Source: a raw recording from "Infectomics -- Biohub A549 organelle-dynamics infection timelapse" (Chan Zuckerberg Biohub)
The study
Live A549 human lung adenocarcinoma cells carrying fluorescent reporters were filmed in 3D on Mantis, a combined label-free and light-sheet fluorescence microscope. With this marker there are three conditions, 81 fields each: uninfected control (well B2), dengue virus at MOI 5 (well B3) and Zika virus at MOI 5 (well B4).

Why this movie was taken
It is one of the many fields of well B3, dengue virus at MOI 5, collected to record cell and organelle dynamics during infection; it was not chosen for what it shows. Left panel: fluorescence, green = CAAX-mScarlet (plasma membrane), magenta = H2B-IFP (nucleus). Right panel: label-free phase of the same field, one plane. There are 11 frames, 120 min apart, from 5 h to 25 h after infection (taking the archive's 'hours post perturbation' as the first frame); 0.260 µm per pixel. No channel reports which cells are infected. The fluorescence is a projection that may not span the cells' whole depth, shown with gamma 0.7 and fixed contrast; the brightest parts can saturate. Bleaching, drift and focus were not corrected. Fields of one well can overlap, so they are not independent replicates.

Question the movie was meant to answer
What, if anything, changes in the cells' membranes, nuclei, shape and number over this period after dengue virus was added?

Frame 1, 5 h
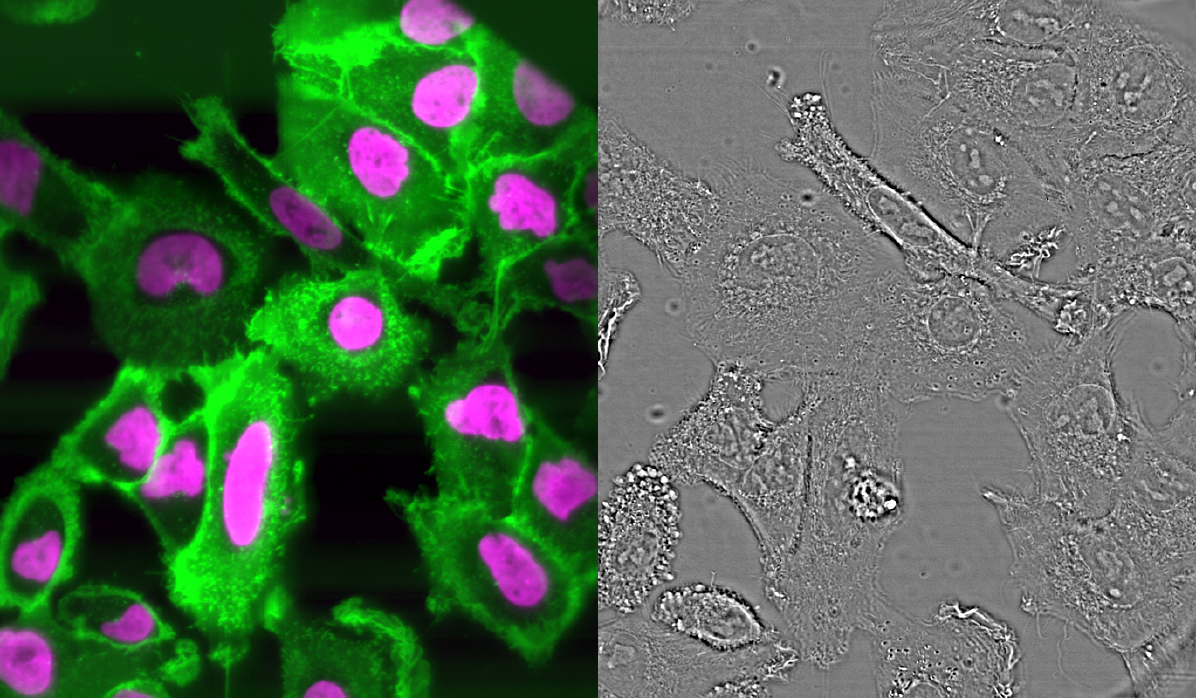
These are A549 lung adenocarcinoma cells, an epithelial line that spreads, crawls and divides on the substrate. CAAX-mScarlet carries a lipid-anchoring motif that holds it mainly in the plasma membrane, while H2B-IFP is built into chromatin. Dengue virus is known to enter by endocytosis, fuse from endosomes and replicate its RNA on remodelled ER in the cytoplasm, with progeny usually released from roughly half a day onward. At a nominal MOI of 5 most cells could be infected, but nothing here identifies which are. The experiment asks whether that hidden cycle alters cell surface, nuclei, shape or number.

At 5 h the population looks largely healthy and adherent. About twenty cells form loose islands with bare substrate between them. Their membranes carry short microvillus-like projections, ruffled edges and bright contacts where neighbours meet or overlap. Phase shows flat cells with granular cytoplasm and distinct nucleoli, and one thicker spindle-shaped cell stretched across the gap. Nuclei are round, elongated, lobed or deeply notched; such variety is common in this aneuploid line and is not by itself a sign of infection. No nucleus shows mitotic condensation. A refractile clump beside the elongated nucleus, with faint H2B specks nearby, is probably remains of a dead cell, on or inside its neighbour.

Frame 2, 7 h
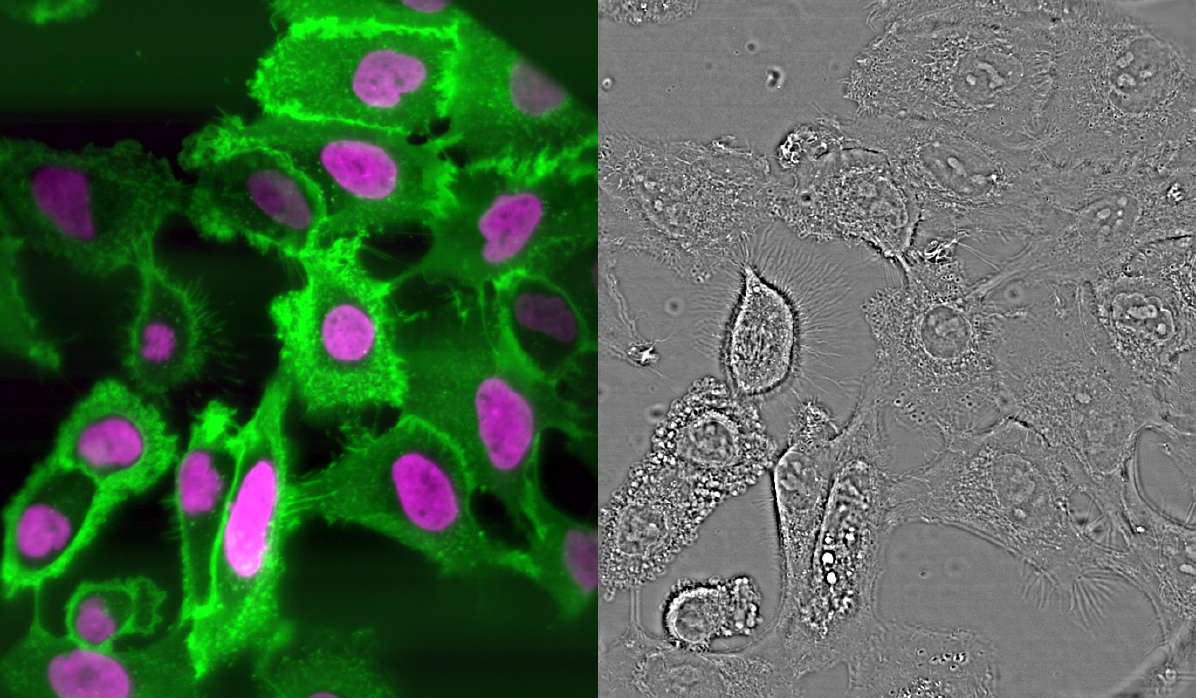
The island's cells are remodelling shape and adhesions, and one is probably in mitosis. The large flat cell with the notched nucleus has contracted into a thick teardrop ringed by fine radial threads, probably retraction fibres left where its spread edge was anchored. Its H2B has shrunk from a nucleus of about 230 µm² to a compact, lobed mass of about 50 µm², now roughly twice as bright as nearby dim nuclei, and phase shows no nucleoli. Condensed chromosomes in prometaphase or metaphase explain this best. Chromatin collapse in a dying cell is less likely, since there are no smooth fragments or blebs; the projection may miss part of so tall a cell.

The spindle cell has shortened into a broader, ruffled form, and cells opposite have moved into the gap, with fibres left along a probable trailing edge. The cell with the elongated nucleus is narrower, and round refractile bodies now lie along its nucleus in place of the clump, possibly engulfed debris being broken down, or vacuoles. Cell number is roughly unchanged. Uninfected A549 cells also crawl and round, so none of this identifies dengue infection.

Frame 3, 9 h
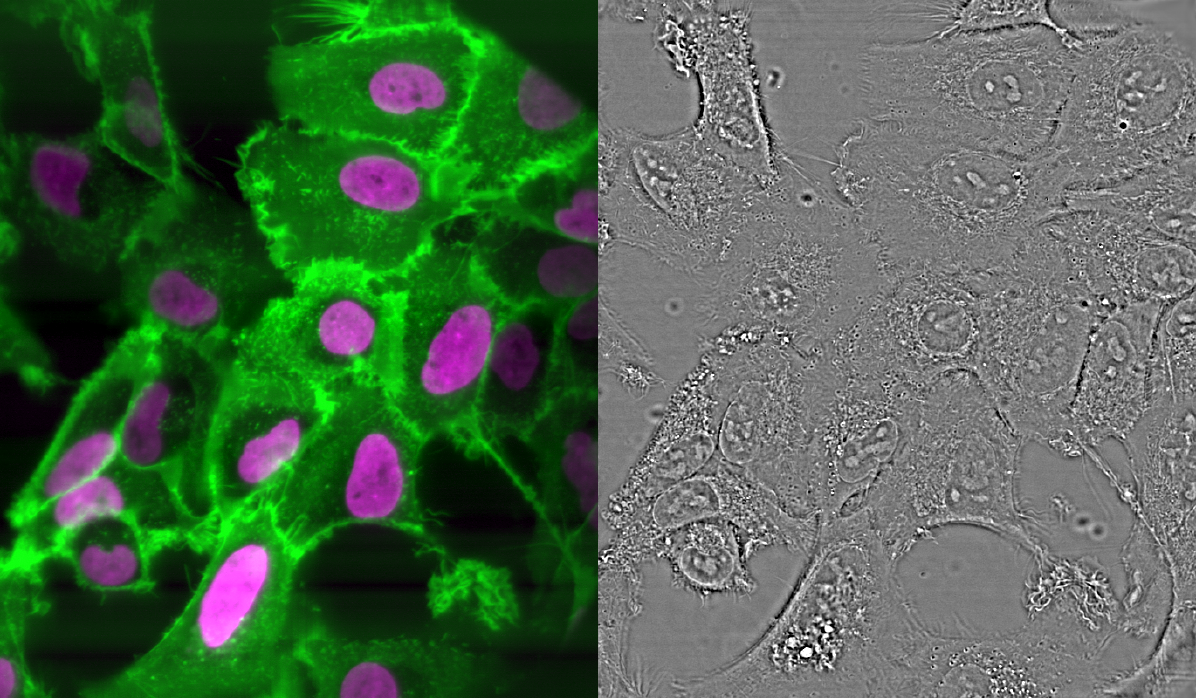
The teardrop cell has probably divided and its daughters have respread, closing much of the gap in the island. Two flat cells with dim, intact nuclei and visible nucleoli now occupy its neighbourhood, where there was one. Their H2B totals are similar, and the other cells nearby can each be followed to another nucleus, so two sisters explain the extra nucleus better than an arrival; anaphase and cytokinesis fell between frames.

Above, the cell that carried debris beside its edge has probably crawled out of the island: a similarly dim nucleus now lies in a narrow cell trailing fibres back toward that site, while its neighbour has spread a broad, ruffled lamella there. Below, concave edges between anchored cells suggest contractile tension, and a nucleus-free ruffled patch is probably a protrusion or shed membrane.

The bright-nucleus cell has gathered its refractile bodies at one pole, perhaps by organelle transport. About 22 nuclei are visible, with arrivals possible; no dengue-specific damage is evident.

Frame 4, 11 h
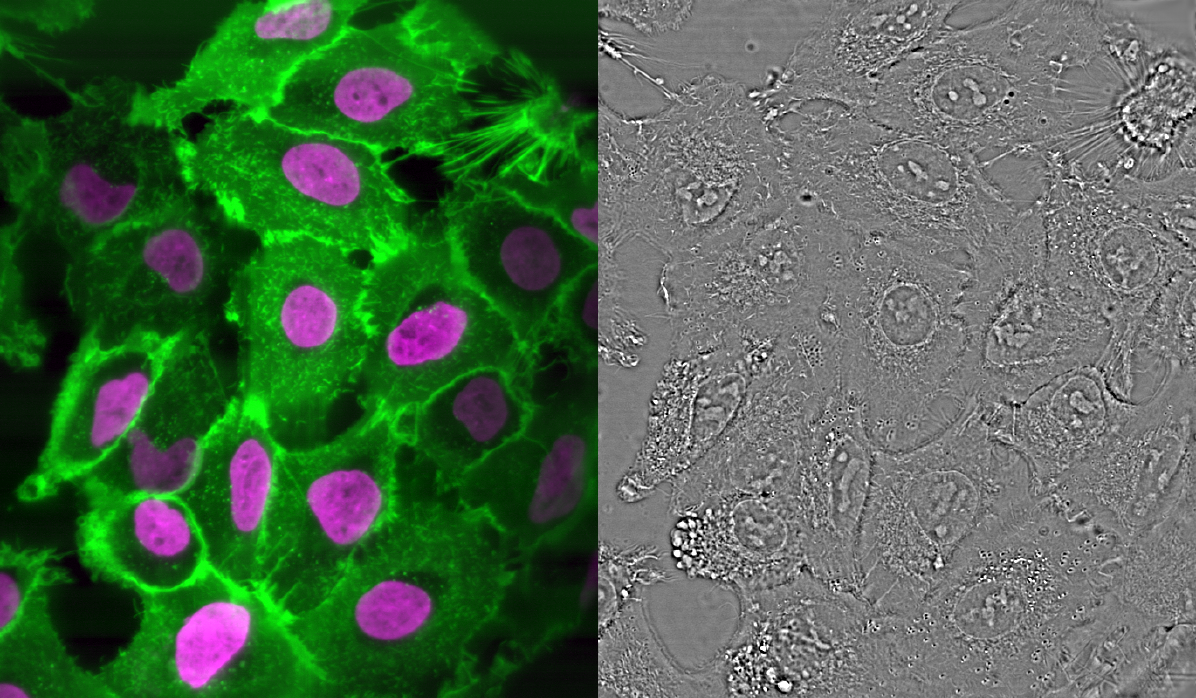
The cells keep crawling and spreading, and much of the island is closing into a more continuous sheet. The cell below the central gap has advanced to meet its neighbours, removing the concave tension edge; the ruffled patch is no longer separate, so it was probably absorbed or covered. The central cell has flattened: its dense ruffles have given way to a smoother surface with scattered short projections.

At the upper right, a cell has contracted into a dense body held by radial retraction fibres, probably the flat, dim-nucleus cell previously there. Its H2B has almost vanished from the projection, which may miss the top of so tall a cell, so chromatin cannot say whether this is mitotic rounding, stress or early death.

The dim kidney-shaped nucleus is more deeply notched, with CAAX puncta still in its hollow, probably Golgi or endosomes clustered near the centrosome. Refractile vacuoles now crowd the outer edge of a cell below it. The narrow migrating cell has probably left the field. Nuclear number is roughly steady, with no widespread cytopathic effect.

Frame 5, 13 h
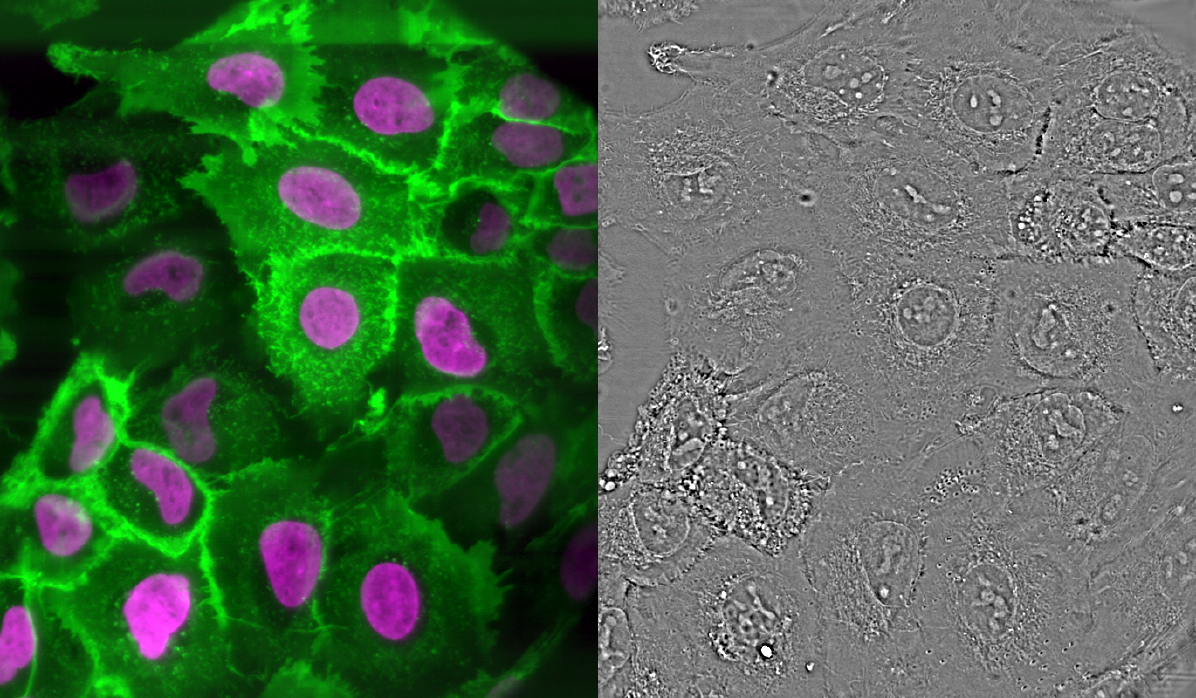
A division now best explains the contracted cell at the upper right: its retraction fibres are gone, and two similar, dim, intact nuclei sit side by side in a compact pair with CAAX-labelled membrane between them. Rounding was therefore probably mitotic rather than early death, though metaphase and cytokinesis fell between frames. Just below, a second cell has probably divided unseen: its single round, dim nucleus has been replaced by two smaller ones in adjoining compact, granular cells, and their H2B sums to about the earlier nucleus's total. An arrival from the nearby edge is possible.

The sheet keeps tightening as cells crawl and spread, closing the gaps below the central cell and at the lower left. The cell with the elongated nucleus there has probably squeezed outward, packing into a dense, granular cluster. The central cell again bears abundant short projections, so its smoother surface was temporary.

The kidney-shaped nucleus has turned, yet CAAX puncta still lie in its hollow. Two other notched nuclei show the same pairing, supporting a juxtanuclear endosome or Golgi cluster rather than chance overlap.

About 25 nuclei are visible, some at the edges. Apparent divisions and continued adhesion argue against widespread cytopathic damage at 13 h, but not against infection.

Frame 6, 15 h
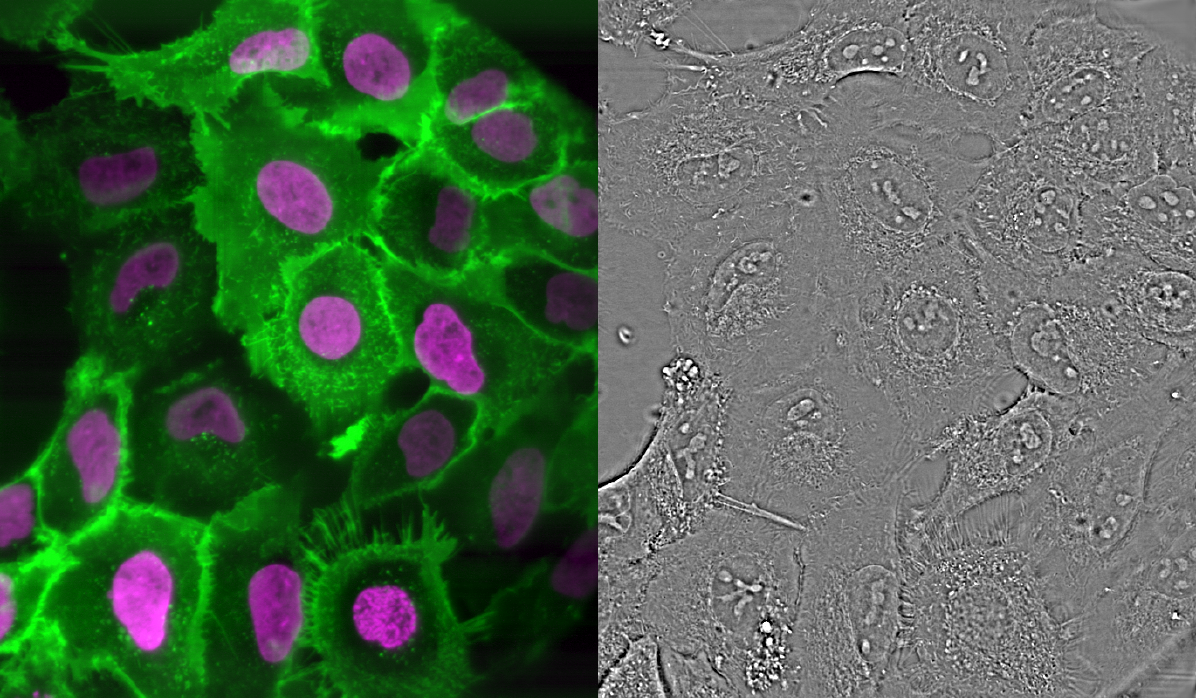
The cell at the lower edge is entering mitosis, and this time the chromatin shows it directly. Its smooth oval nucleus has become round, with H2B resolved into a dense mesh of threads and grains, and phase no longer shows clear nucleoli. This fits late prophase: chromosomes are condensing and nucleoli disassembling, but no metaphase plate has formed. Its spread edge has drawn in, leaving a fringe of fibres still anchored to the substrate and neighbours. Chromatin is threaded throughout rather than collapsed into smooth clumps, which argues against apoptosis.

In the lower-left cluster, the cell with the curved nucleus has probably crawled outward: straight fibres point back toward its former site, and the sheet around the kidney-shaped nucleus has spread there. The cell above the central one has extended a broad, smooth lamella. The bright-nucleus cell carries more refractile bodies at one pole, perhaps vacuoles or digested debris.

About 22 nuclei remain in view; the small drop probably reflects cells leaving. Cycling continues, though this cell's infection status is unknown.

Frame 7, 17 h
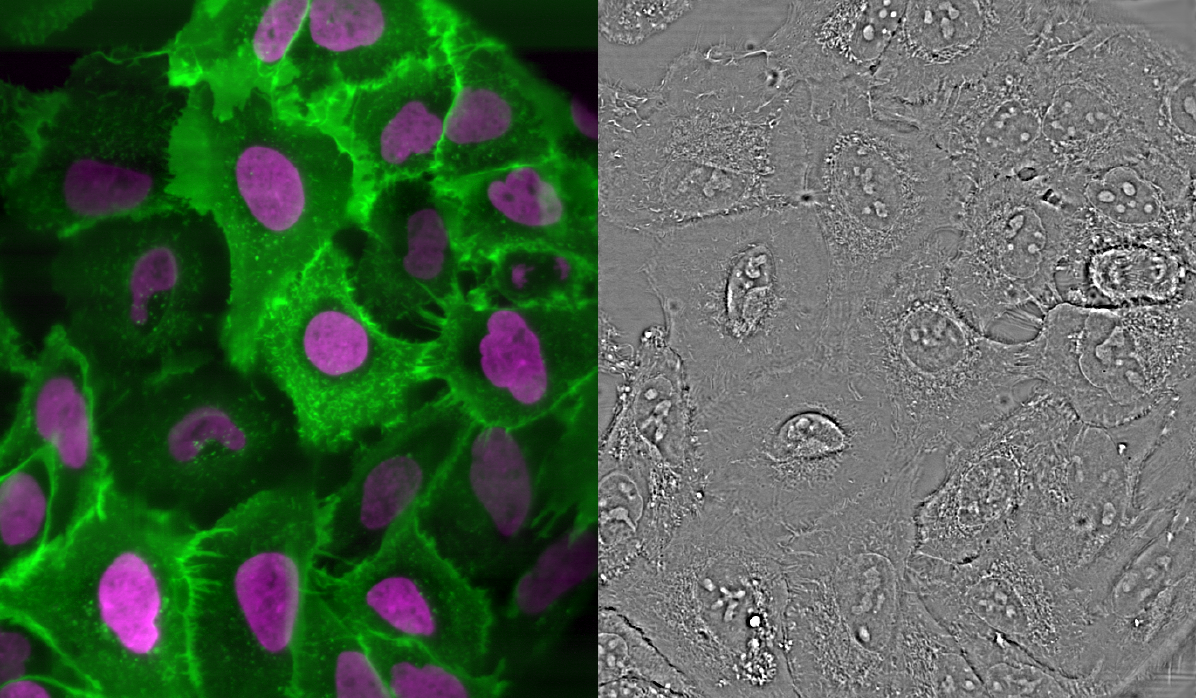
At the right edge a cell is in anaphase: phase shows a thick, refractile body holding two parallel bands, and H2B resolves them as two irregular, condensed plates about 11 µm apart, the sister chromosome sets moving to opposite poles. The prophase cell at the lower edge has probably completed division too. Its threaded chromatin is gone, and a smaller nucleus with similarly strong H2B lies near its former site in a spread cell. Two more nuclei have appeared just below, and one could be its sister, but the gap is too long to assign the pair.

Two notched nuclei have bent further around their CAAX puncta, one drawn into a comma with a thin tail, and phase now shows steep rims. In other cells, flavivirus replication compartments bend the nucleus into a bean, but dengue's matured only by 48 h [PMC8699624], and these notches preceded this interval.

The bright, lobed-nucleus cell has moved outward, opening a fibre-spanned gap beside the central cell. About 26 nuclei are visible.

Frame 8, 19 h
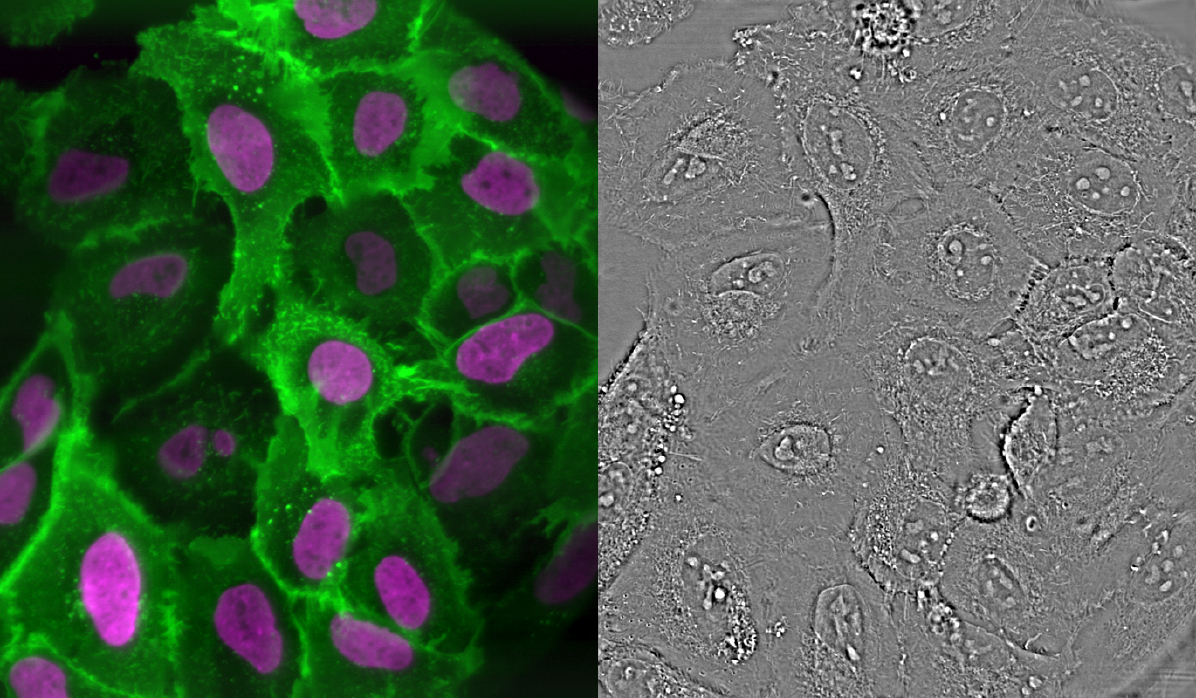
The anaphase cell at the right edge has completed mitosis: two dim, intact nuclei now sit in flattening neighbours with a clear border between them. Below the central cell another is probably in late division. The flat, dim-nucleus cell there has rounded into two touching refractile bodies, a spindle and a sphere about 12 µm across, and its nucleus has left the projection except for a faint H2B speck. Neither body blebs, so cytokinesis is likelier than death, but chromosomes cannot be seen to prove it.

The two most deformed nuclei take opposite paths. The comma-shaped one has broadened to a shallow notch as its CAAX puncta spread out beside it, so that deformation is reversible, perhaps reflecting eased cytoskeletal pressure. The kidney-shaped one now shows a main body and a small separate lobe with puncta between; a thin, unseen bridge or a true micronucleus could explain this. Its cell stays spread and its chromatin is not condensed, which argues against apoptosis.

A new blebby refractile body at the upper edge lacks clear H2B, and a nucleus beside it has gone from view; it may be a dying cell or debris. About 23 nuclei remain, still without widespread cytopathic damage.

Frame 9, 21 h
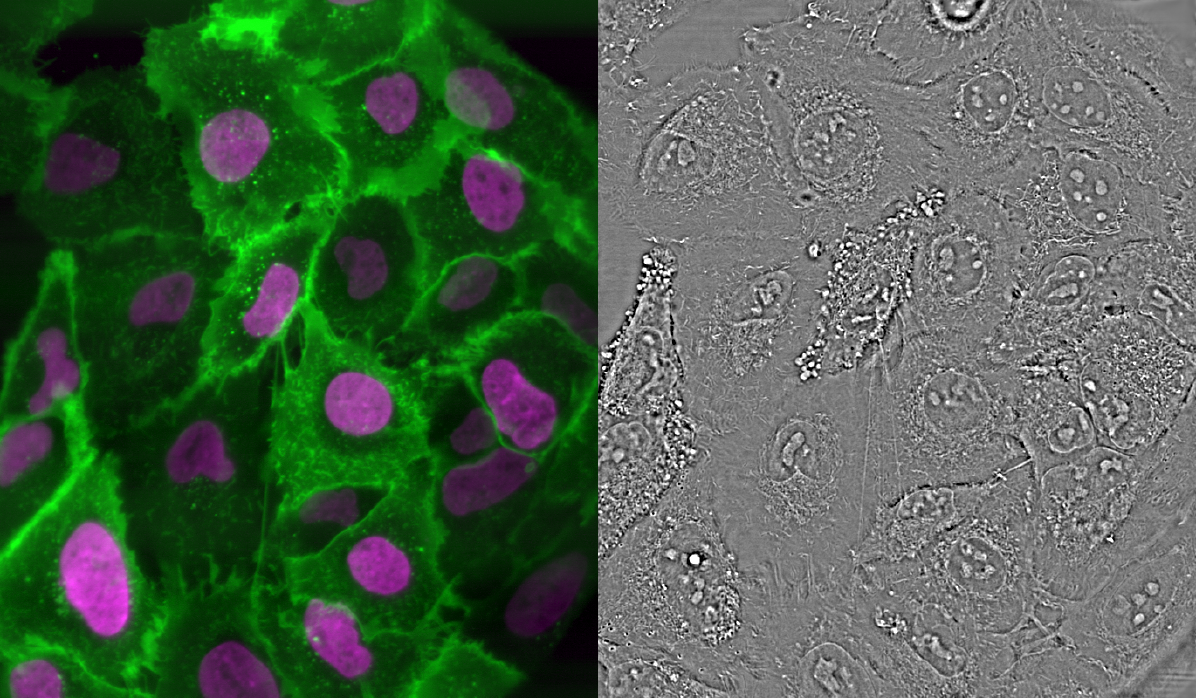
Another division has finished. Where two rounded bodies touched below the central cell, two small, dim, intact nuclei now lie in separate spreading cells, and phase shows a thin, straight strand with a central knot running between them, probably the intercellular bridge and midbody left by cytokinesis.

The cell with bright CAAX puncta appears to have crawled about 60 µm in two hours, slipping between the central cell and the dim flat cells. A rod-shaped nucleus with a similar H2B total, flanked by similar puncta, now lies there, and long, straight retraction fibres run from its rear toward the site it vacated. Its refractile vesicles have gathered at both ends. The cell above has withdrawn its long tail, and its nucleus has rounded, consistent with relief of stretching along that axis.

The separated lobe of the kidney-shaped nucleus has rejoined a heart-shaped whole, still notched around its puncta. An unseen bridge at 19 h is therefore more likely than a micronucleus, and the constriction was reversible.

A smooth refractile body at the upper edge could be mitotic or dying. Granular vesicles crowd the left-edge cells, but about 25 nuclei remain, and division and motility at 21 h argue against general cytopathic collapse.

